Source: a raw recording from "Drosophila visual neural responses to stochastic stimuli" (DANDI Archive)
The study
The authors altered ion channel expression in single cell types of the fly motion-detection circuit to ask how the timing of excitatory and inhibitory inputs sets the speed tuning of the direction-selective T4 (light-edge) and T5 (dark-edge) cells.

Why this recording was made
It is one of many two-photon sessions across genotypes. Going by its label, this female fly is a genetic control: it carries the slo overexpression transgene with no target cell type. T4 and T5 neurons in the optic lobe of the living fly express GCaMP6f, which brightens as calcium rises. Left panel: fluorescence at one fixed contrast. Right panel: change from each pixel's 25th percentile in this clip (dF/F, about -41% black to +331% white, dim pixels damped). The session included random gratings, but what was shown during this clip is not stored. Each frame averages 4 raw frames, about 0.31 s, so faster events are blurred; the clip covers 0 to 59.69 s, the start of a longer recording. Times assume 13 Hz (a series header says 3 Hz, taken as an error). Frames appear already motion-corrected, so black margins and jumps can occur; horizontal stripes or uniform flicker are probably stray stimulus light. Scale and orientation are not recorded. The clip was not chosen for its content and may be uneventful.
Question: does fluorescence in the labelled neurons change during this minute, and if so where, when and for how long?

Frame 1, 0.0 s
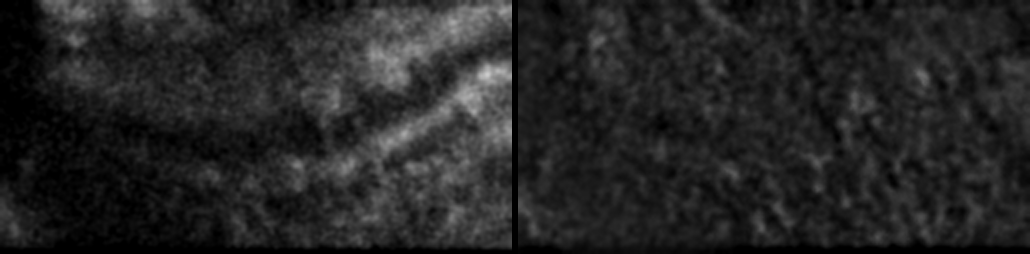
T4 and T5 neurons compute local motion in the fly's optic lobe, and GCaMP6f here reports their calcium. From other work, T4 dendrites in medulla layer 10 collect light-edge signals and T5 dendrites in lobula layer 1 collect dark-edge signals. Each cell combines excitatory and inhibitory inputs from neighbouring points in visual space, so motion in its preferred direction drives it most strongly. Axons of both types end in the lobula plate, in four layers, one per direction. Slo is a calcium-activated potassium channel that shapes the timing of electrical signals. Because this fly carries the slo transgene without a target cell type, its circuit should show roughly normal speed tuning, the reference for the altered flies.

The labelled processes form a narrow, dense band alongside a broader, patchy territory, with a weakly labelled gap between them. These are probably neuropil layers packed with T4/T5 arbors, but I cannot assign medulla, lobula or lobula plate without orientation or scale. Brightness here reflects indicator amount and arbor density as well as calcium, so the bright band need not be more active. The dF/F panel shows only scattered, weak speckle and no coherent rise along either band, so the population appears near its resting level, without a clear visual response.

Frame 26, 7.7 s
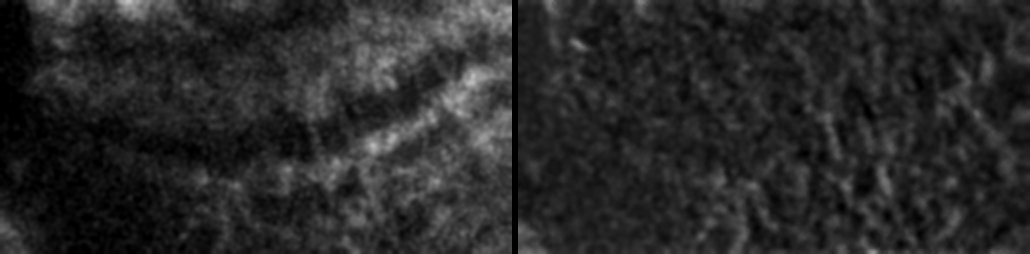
The T4/T5 population stays close to rest through most of these eight seconds. Across the labelled tissue, arbors are about 10% brighter from 0.3 to 1.5 s than at 2 to 3.5 s. That could be a weak response as the session starts, but settling focus would look the same. A faint lift in dF/F follows the dense band at about 2.5 to 3.7 s, but the band shifts position at the same time and the image margin jumps, so displaced arbors explain it as well as activity does. From about 5 s, thin streaks appear among the arbors below the band and across the gap. Many lie beside matching dark streaks, as expected when fine neurites slide slightly sideways or out of focus. The living brain probably moves with muscle activity or breathing-like pumping.

One brief local event stands apart. At 7.4 s two small spots near the band's dim end nearly double in brightness within one frame, then lose more than half of that rise by 7.7 s, while nearby arbors keep their places. A few arbors probably took up calcium for a moment.

In other recordings, preferred motion raises calcium across patches of one layer, which is absent here. Either no effective stimulus arrived or responses were mostly too small or brief to resolve.

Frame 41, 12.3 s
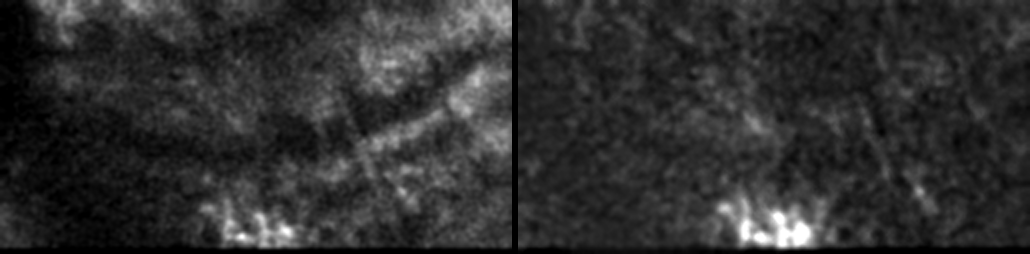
A local group of T4/T5 neurites now shows a strong calcium rise, the strongest activity so far. A faint streak beside the dim end of the dense band lights up at 11.4 s, and the arbors there brighten further at 11.7 s. By 12.3 s that patch has faded and a neighbouring cluster of spots and short processes, further toward the bright end, is near the top of the dF/F range. The rest of the band holds its position, so tissue shift or stray light explains this poorly.

T4/T5 arbors form a map of visual space, so a handover between neighbours would fit a local moving edge exciting adjacent columns in turn. The stimulus record is missing, but comparable recordings from other control flies show strong bursts within about a second of this time, so a shared visual stimulus is much likelier than spontaneous activity. Across the gap, a patch toward the dim end rises weakly at 11.7 s and another further along at 12.3 s, probably arbors of the same columns.

Smaller spots brighten earlier at the band's bright end (8.3 to 9.8 s) and across the gap from it (peaking at 9.8 s). The band-end spots persist despite image shifts, so they are probably modest calcium responses, largely gone by 10.8 s.

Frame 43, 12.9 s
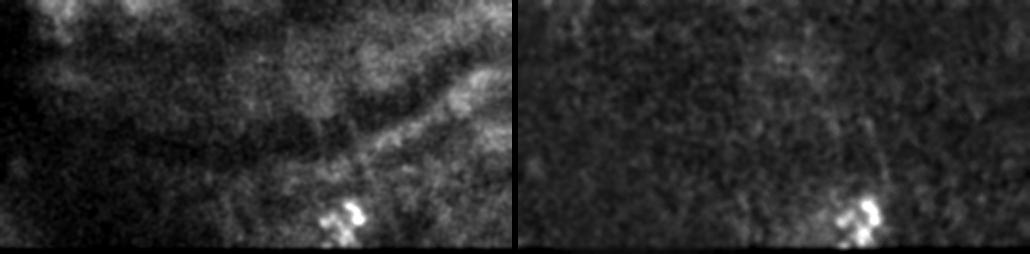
The calcium rise passes from one group of T4/T5 arbors to the next, always toward the band's bright end. The cluster that was active at 12.3 s has largely faded by 12.6 s, when spots beside it brighten; by 12.9 s these too have dimmed and a compact group further along is brightest. The dense band stays in place, and each group has its own pattern of processes, so different neurites are switching on in turn, not one bright structure sliding.

Counting from the first faint streak at 11.4 s, the handover has run for about 1.5 s at a steady pace, which strengthens the moving-edge reading. Other control flies of the same kind show a sweep in the same direction at nearly the same time after the start. That points to a visual stimulus rather than a spontaneous wave, although the stimulus itself is not recorded. Each group stays above half its peak for only one or two frames (0.3 to 0.6 s), so its calcium drive is probably brief, with rapid clearance and GCaMP6f's fast decay.

The band itself barely responds. Across the gap, a faint diffuse rise moves the same way from 12.0 to 12.9 s, keeping rough pace with the arbors below. It is weak, but its steady progress makes arbors of matching columns a reasonable explanation.

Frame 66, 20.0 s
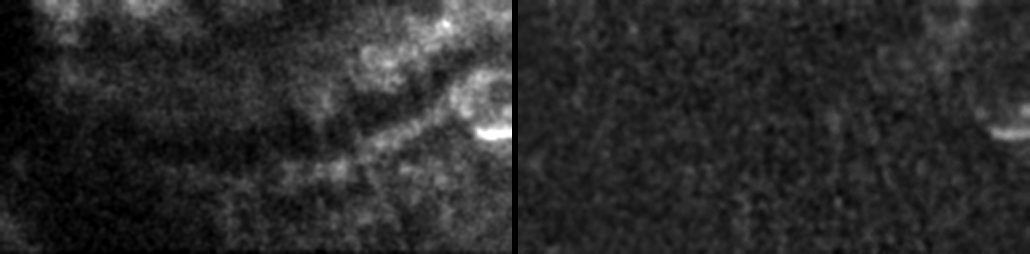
The calcium response seen at 12.9 s is still strong at 13.2 s, has lost most of its rise by 13.5 s and is over by 14.2 s, so that group of T4/T5 arbors was strongly active for a little under a second. A small spot further toward the band's bright end and a faint lift across the gap at 14.2 s could be the tail of the handover, but both are near noise. The population then stays close to rest until at least 18.8 s. Faint neurites crossing the gap come and go without a clear rise, so slight tissue movement explains them better than activity.

At 20.0 s a separate response begins at the bright end of the band: a short curved process brightens strongly under a rounded outline, and patches across the gap brighten more weakly. The rest of the band holds its position, so calcium entry is more likely than a shift, although a local change of focus could contribute to the outline. The rise on both sides modestly supports linked arbors in matching columns, probably driven by a new local stimulus.

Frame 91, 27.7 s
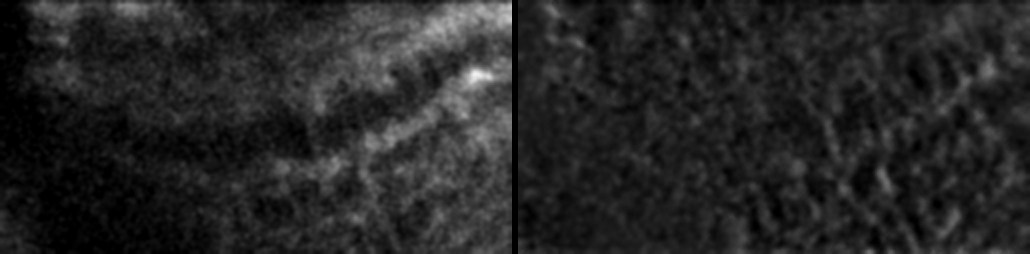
The response at the band's bright end spreads among T4/T5 arbors and ends by 22.5 s. The curved process and two spots nearer the band are brightest at about 20.6 s; at 21.2 s the spots outshine it as both fade. The rounded outline remains after they fade, so it is probably resting anatomy, and calcium explains the earlier brightening better than a focus change.

A second strong sweep then crosses the arbors below the band. It starts as a faint streak near the dim end at 23.7 s, with a weak patch across the gap beside it. Arbors further along brighten at 24.0 and 24.3 s, a row of very bright spots follows at 24.6 to 24.9 s, and two last spots remain at 25.2 s. The path, order and pace match the 11.4–12.9 s handover, which began about 12.3 s earlier. Other control flies also respond at this time, most with a sweep the same way, so a repeated moving edge is the best explanation.

A long thin neurite further toward the bright end is raised from 25.5 to 26.8 s, strongest near 26.2 s, perhaps a later, slower part of the same response. By 27.7 s these responses are gone. Paired light and dark streaks mark tissue movement, so the brighter band end is not clear activity.

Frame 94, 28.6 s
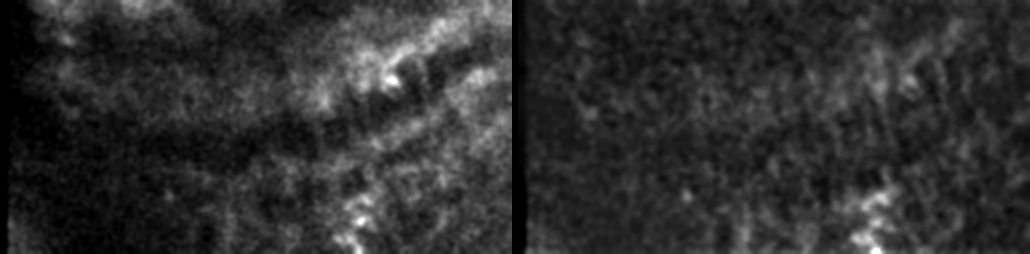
Several groups of T4/T5 arbors become active within about a second, the most widespread response so far. Below the band, a compact cluster brightens at 28.0 s. By 28.3 s calcium is spreading through neighbouring spots and thin processes, and by 28.6 s a group further toward the bright end is strongest. Activity again shifts toward the bright end, but more slowly and less tidily than in the 11.4–12.9 and 23.7–25.2 s sweeps. A forked process nearer the dim end peaks later than the first cluster, at 28.3 s, and then fades, so more than one site is being driven and a single edge fits poorly.

Across the gap, the neuropil edge brightens widely. Its rise begins nearer the bright end and by 28.3 s includes patches nearer the dim end, roughly opposite to the order below. That weakens a simple matching-columns reading: the two territories may map space differently or respond to separate inputs.

The image shifts, but focal brightening on both sides of a quiet band favours calcium over movement. Unlike the earlier sweeps, this response is weak or absent at the same time in other control flies. It could be a stimulus suited to this patch of the map, or activity linked to the fly's own movement.

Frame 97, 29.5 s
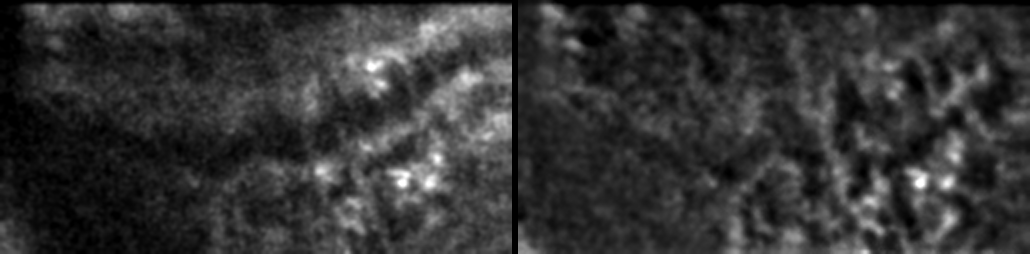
The wave of activity keeps moving through the T4/T5 arbors below the band, toward the band's bright end. By 28.9 s the 28.6 s group has mostly dimmed and a neighbouring arc and elongated process light up strongly. These fade sharply by 29.2 s, and by 29.5 s a fresh set of spots is bright, mostly further along. One lies so close to the 28.9 s group that it could be renewed activity there.

The tissue shifts during this second, leaving paired light and dark streaks over much of the field. The shift runs against the direction of the sequence, so it cannot have carried bright arbors along, though movement out of focus may deepen the 29.2 s dip. Otherwise the pause suggests drive arriving in steps, as when an edge crosses successive columns, or a second stimulus.

Across the gap, the edge stays patchy with matched dark streaks, so I cannot claim new calcium there.

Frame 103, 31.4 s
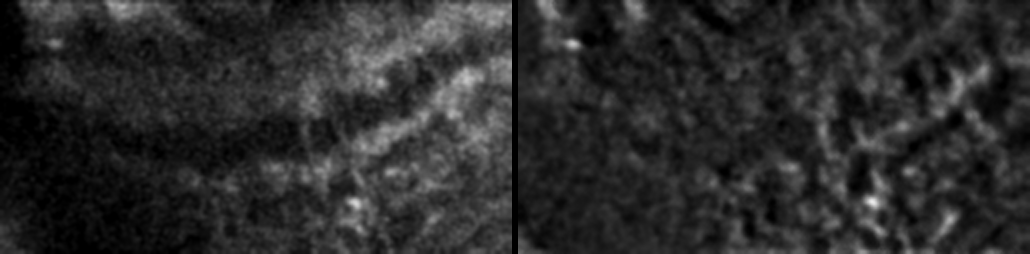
The wave of T4/T5 activity ends here. The spots that were bright at 29.5 s are much dimmer by 29.8 s and near their surroundings by 30.2 s, with no comparable group lighting up further along. Including its start at 28.0 s, this response lasted about two seconds. Calcium entry has probably stopped, leaving clearance and GCaMP6f's decay to finish the signal.

One small spot back toward the dim end then brightens at 30.8 s, fades at 31.1 s and is bright again at 31.4 s. It could be one arbor driven twice, but an arbor moving in and out of focus would look similar. It starts no new sequence.

The dense band's lift, strongest near the bright end at 30.2 s, runs beside a matching dark line, so displacement explains most of it. Across the gap, a bright spot fades and returns at 30.8 s as the image shifts, again not clear calcium. A short process furthest below the band stays raised throughout, either from slower calcium or a lasting change of focus.

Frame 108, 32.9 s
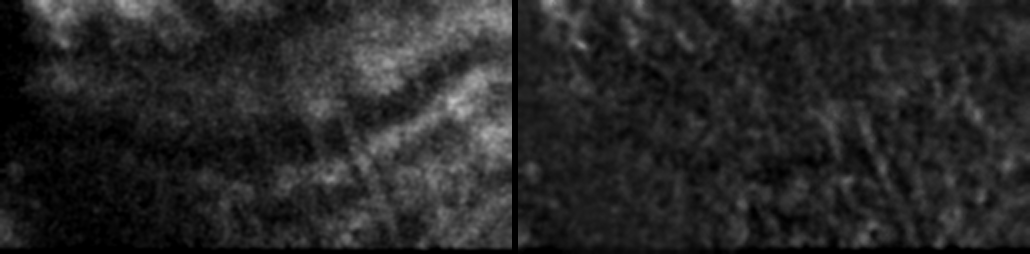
The T4/T5 population settles back toward rest, and no new handover begins. The small spot below the band that was bright at 31.4 s dims at 31.7 s and is gone by 32.0 s, which fits calcium clearance or an arbor leaving focus. At 32.0 s a few neighbouring spots further toward the band's bright end rise weakly, then fade by 32.6 s. They could be a small, brief response, but they light up together rather than in turn.

Across the gap, a spot on the neuropil edge brightens from 31.7 s, peaks at 32.0 s and fades by 32.6 s, probably local calcium or a focus change.

The band's lift and its dark partner weaken at 32.0 s, return at 32.3 s and vanish by 32.9 s as the tissue shifts again, supporting displacement. The short process furthest below the band comes and goes with them, so position or focus now explains it better than the slower calcium I considered. Faint paired streaks at 32.9 s trace a neurite crossing the band, not activity.

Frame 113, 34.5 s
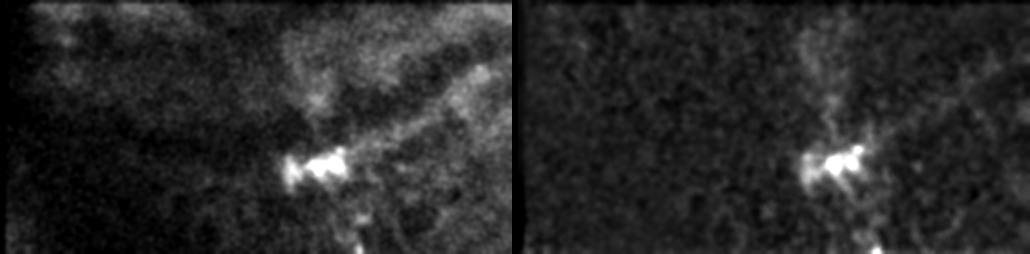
The middle of the dense band now responds strongly for the first time in the clip. A few adjoining T4/T5 arbors near its dim end show a modest spot at 34.2 s, then a cluster of very bright lobes at 34.5 s, so most of the calcium rise occurs within about one frame. The image shifts at this moment, but resting arbors nearby are far too dim to produce this by displacement.

Directly across the gap, a diffuse patch brightens too, joined to the cluster by a thin process, and a spot further below the band lights up. These sites lie roughly along the course of the neurites that cross the band. Calcium is therefore probably rising in several compartments of the same few cells, or in cells of one column, which revives the linked-columns idea I weakened at 28.6 s. Other control flies also respond strongly within a second or two of this time, so a visual stimulus is a better explanation than spontaneous activity.

The band's lift at 33.5 to 34.2 s, with its dark partner, is again mostly movement.

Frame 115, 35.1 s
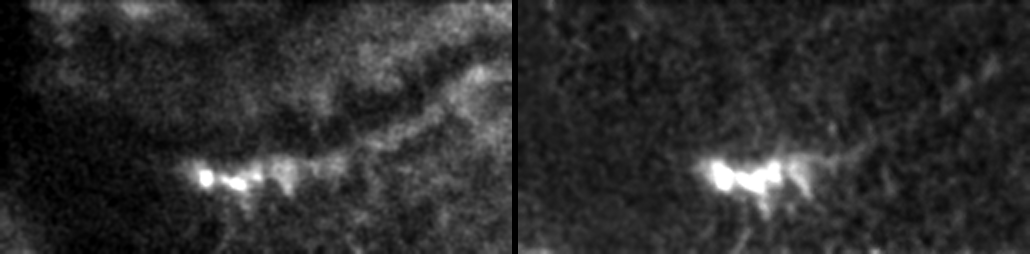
Calcium activity now travels along the dense band itself, away from its bright end. The lobes brightest at 34.5 s dim through 34.8 s and are faint by 35.1 s. Their neighbour, with its tapering process, peaks at 34.8 s and then fades in place, while new lobes light up one or two further along per frame. The rest of the band holds still, so successive arbors are being recruited. Each lobe probably contains arbors of one or a few neighbouring columns, driven in turn by a moving edge. Other control flies show a sweep in this same direction at nearly the same time, which argues against a spontaneous wave.

The direction is opposite to the two earlier sweeps below the band, and the strongly active sites do not overlap with theirs. In the lobula plate, T4/T5 terminals in neighbouring layers can prefer opposite directions (PMC7069908), so the band and the territory below it are probably two such layers. The active lobes extend beyond what I called the dim end, so the 34.5 s response was part of a moving sequence, not an isolated local one.

Below the band, the earlier spot fades and a faint neurite brightens beneath the new lobes, supporting linked compartments. Across the gap, the first patch fades and a much weaker lift appears further from the bright end at 34.8 to 35.1 s, modest support for linked columns.

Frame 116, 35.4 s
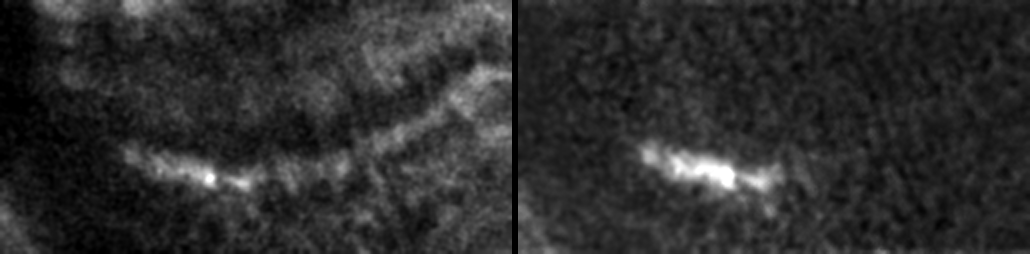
The wave of calcium keeps moving away from the band's bright end and now recruits a long stretch of T4/T5 arbors that was nearly invisible at rest. At 35.1 s only a faint halo lay ahead of the leading lobe; by 35.4 s a continuous, knobbly strip beyond it is bright. The leading lobe stays in place while those behind it dim and the first tapering process nearly disappears, so new arbors are switching on rather than the tissue sliding.

The front covers more ground in this frame than in the previous ones, but the new strip is less intense than the lobes were. Probably several neighbouring columns were driven within one 0.3 s average, by a faster edge or by near-simultaneous input. The band therefore extends well past what I called its dim end, where sparse arbors or low resting calcium hid it.

Across the gap, a faint diffuse lift has moved on with the wave and lies roughly opposite the active strip. The faint neurite beneath the lobes has faded. Linked compartments gain only modest support here.

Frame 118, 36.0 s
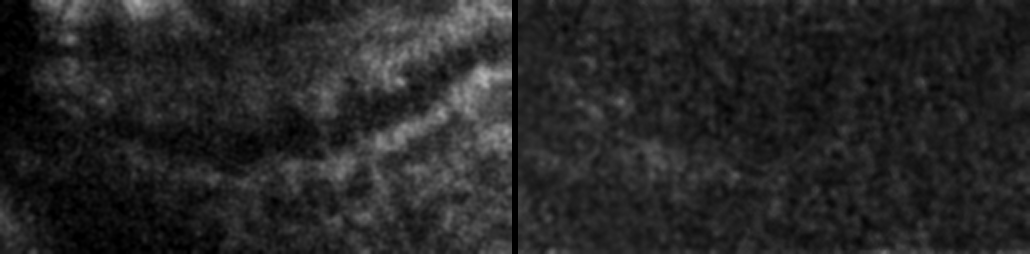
The wave along the dense band ends here, about 1.5 s after the 34.5 s burst. By 35.7 s the whole active stretch has dimmed sharply, and by 36.0 s only a faint trace remains. The tapering process and the brightest lobe lose most of their signal first, while the T4/T5 arbors recruited last, furthest from the bright end, are the strongest at 35.7 s. That order fits each group decaying after its own brief drive.

Calcium entry has probably stopped, and the fall within two frames points to quick clearance and GCaMP6f's fast decay. The rounded outline at the bright end also changes at 36.0 s, so a focus shift may exaggerate the final drop, but much of the fading came before it.

No arbors further along take over, so the edge may have stopped, left the imaged map or lost effect. Across the gap, a few small spots near the strip's far end brighten at 35.7 s and fade by 36.0 s. They continue the weak lift that has moved along that side with the wave, so arbors in matching columns probably shared the drive.

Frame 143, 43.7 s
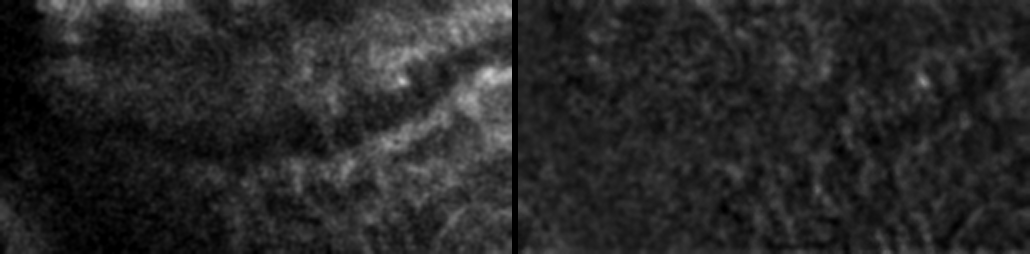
The T4/T5 population returns to rest after the wave. By 37.2 s the stretch recruited last is no longer raised, so its calcium signal has cleared, and no strong response follows through 40.0 s. A thin lift along the dense band at 38.5 s, with streaks crossing nearby neurites, fits slight tissue movement better than calcium.

A modest response then appears in a few short lobes near what I called the band's dim end. They brighten by about a third within one frame at 40.3 s, stay raised with small fluctuations until about 42.5 s, and are back at baseline by 43.1 s. The image barely moves meanwhile, so sustained calcium in a few adjoining columns is likely, although these lobes already stand out at rest and a focus change could contribute. Neighbouring arbors do not take over, so this differs from the travelling wave.

At 43.7 s a compact spot brightens on the neuropil edge across the gap, toward the bright end. It outshines its surroundings, probably from local calcium entry, but widespread streaks show the tissue shifting, so displacement remains possible.

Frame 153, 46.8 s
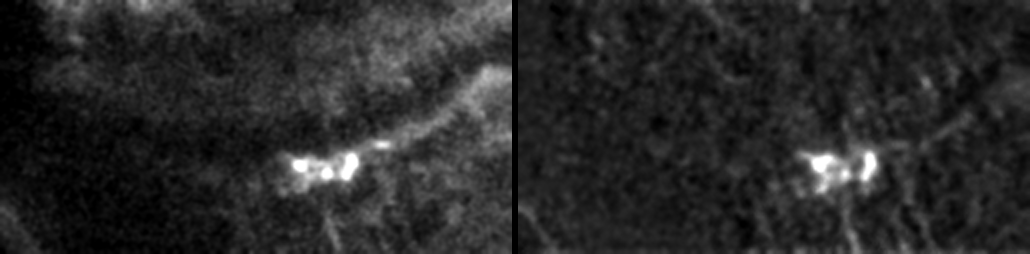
Calcium surges into a few adjoining T4/T5 arbors near what I called the dense band's dim end, the second strong response along the middle of the band. These arbors are near rest at 46.2 s. At 46.5 s one compact lobe is suddenly very bright, with a small bead beside it toward the bright end; by 46.8 s neighbouring lobes on the other side have joined it. Each rise takes about one frame. The resting band keeps its place and is far too dim to produce this by displacement.

A thin neurite beneath the lobes brightens too, which supports calcium rising in connected compartments of the same cells. Across the gap I see no clear matching rise. The start resembles the 34.5 s burst about 12.3 s earlier, on the same stretch, and recruitment already runs away from the bright end. Other control flies also respond at about this time, so a repeated visual stimulus probably drives it.

Earlier, a faint diffuse patch across the gap at 44.3 s largely fades by 45.2 s, perhaps weak calcium. The 43.7 s spot dims and returns weakly amid image shifts, so displacement now explains it at least as well as calcium.

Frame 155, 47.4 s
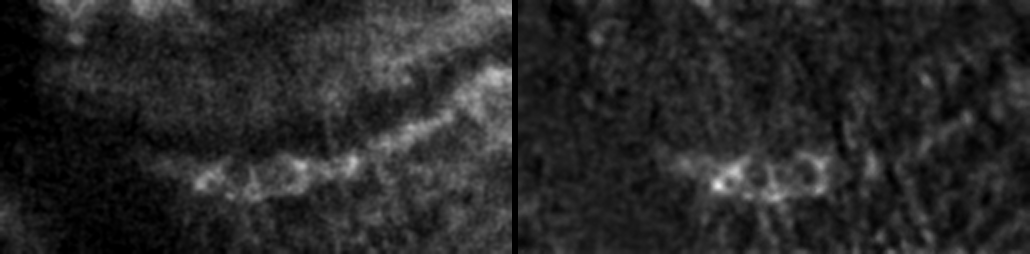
The calcium surge becomes a second wave along the dense band, moving away from its bright end as the 34.5 to 36.0 s wave did. By 47.1 s the 46.8 s lobes have begun to dim, while a curved process and a long lower edge further along light up. By 47.4 s these fade in turn, and a compact group of T4/T5 arbors beyond them is brightest, with a faint lift further ahead. The resting band stays in place, so new arbors are being recruited. The same direction, stretch and pace as before fit a repeated moving edge. Other control flies show a sweep in this direction at about the same time, so a recurring spontaneous wave is unlikely.

The neurite beneath the first lobes fades as another lights beneath the newly active arbors, strengthening the case that each neurite and the arbor above it belong to the same cells.

The active processes now outline round dark spaces, probably unlabelled fibres or cell bodies between the arbors. Across the gap, faint paired light and dark streaks suggest displacement, not a matching response.

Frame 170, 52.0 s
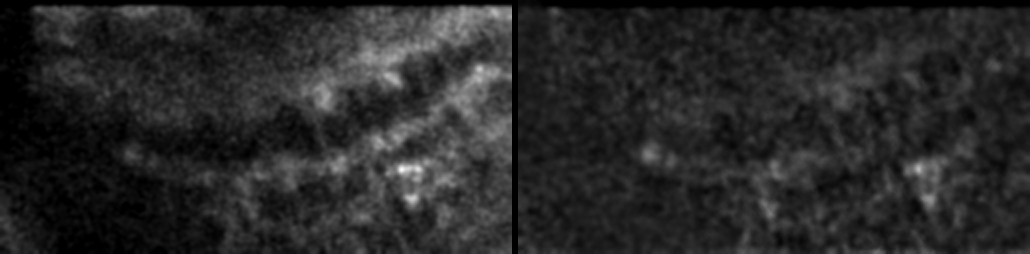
The second wave along the dense band ends after crossing its far stretch. At 47.7 s a strip of T4/T5 arbors beyond the 47.4 s group is at its brightest, continuing away from the bright end. By 48.0 s the 47.4 s arbors are small faint rings and the strip is fading, and by 48.9 s it is barely visible. Counted from 46.5 s this wave lasted about 1.5 s, like the first, with similarly fast calcium clearance. Its far stretch rises less than half as much as in the first wave, so the drive was weaker there or suited fewer of these arbors.

The population then stays near rest through 51.1 s. A ring of processes in the band stands out again at 49.8 s beside a dark partner, so movement explains it better than renewed activity. The whole field dims slowly over this time, as focus drift would produce.

At 52.0 s a compact cluster below the band and a spot at its far tip brighten, as do spots on the neuropil edge across the gap, though those rise little in dF/F, and a bead at the band's far end. The image also jumps and the field brightens overall, suggesting a focus change. The cluster probably includes some calcium, since it changes far more than its surroundings, but newly focused arbors could look similar.

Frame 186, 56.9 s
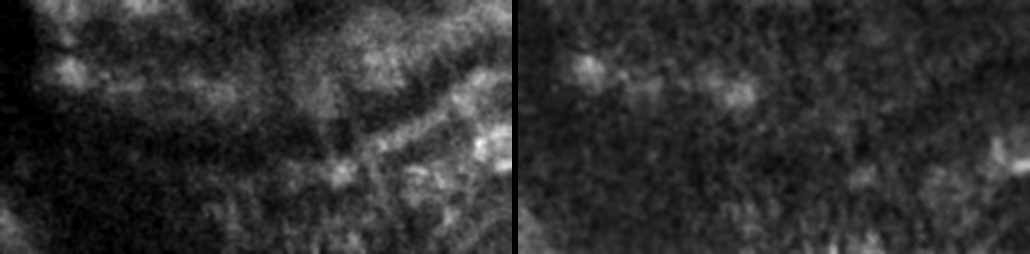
Separate groups of T4/T5 arbors become active at different times, and the cluster seen at 52.0 s now looks like a real calcium response. By 52.9 s its arbors and the spot at its tip are far brighter in the same place; they fade from 53.5 s and are gone by 54.5 s, so the focus change I considered is less likely. A strip of the neuropil edge across the gap lifts weakly at 52.3 to 52.6 s. A small group deeper below the band is also raised at 52.9 s, and a different compact spot is near the top of the dF/F range at 54.5 s. They trace no clear handover, and other control flies are nearly quiet at this time, so this activity may be particular to this fly or its patch of the map. The band's thin lift at 54.5 s, with its dark partner, is again displacement.

After quiet at 55.4 and 56.0 s, widely separated arbors rise. Across the gap, a patch furthest toward the dim end brightens at 56.6 s, and by 56.9 s it has strengthened and a second patch further along, joined by a faint strip, has lit up. Activity there is therefore moving toward the bright end. Arbors below the band's bright end brighten strongly by 56.9 s, and their neighbours weakly. The band stays quiet, so one extended stimulus or several inputs probably drive separate points of the map.

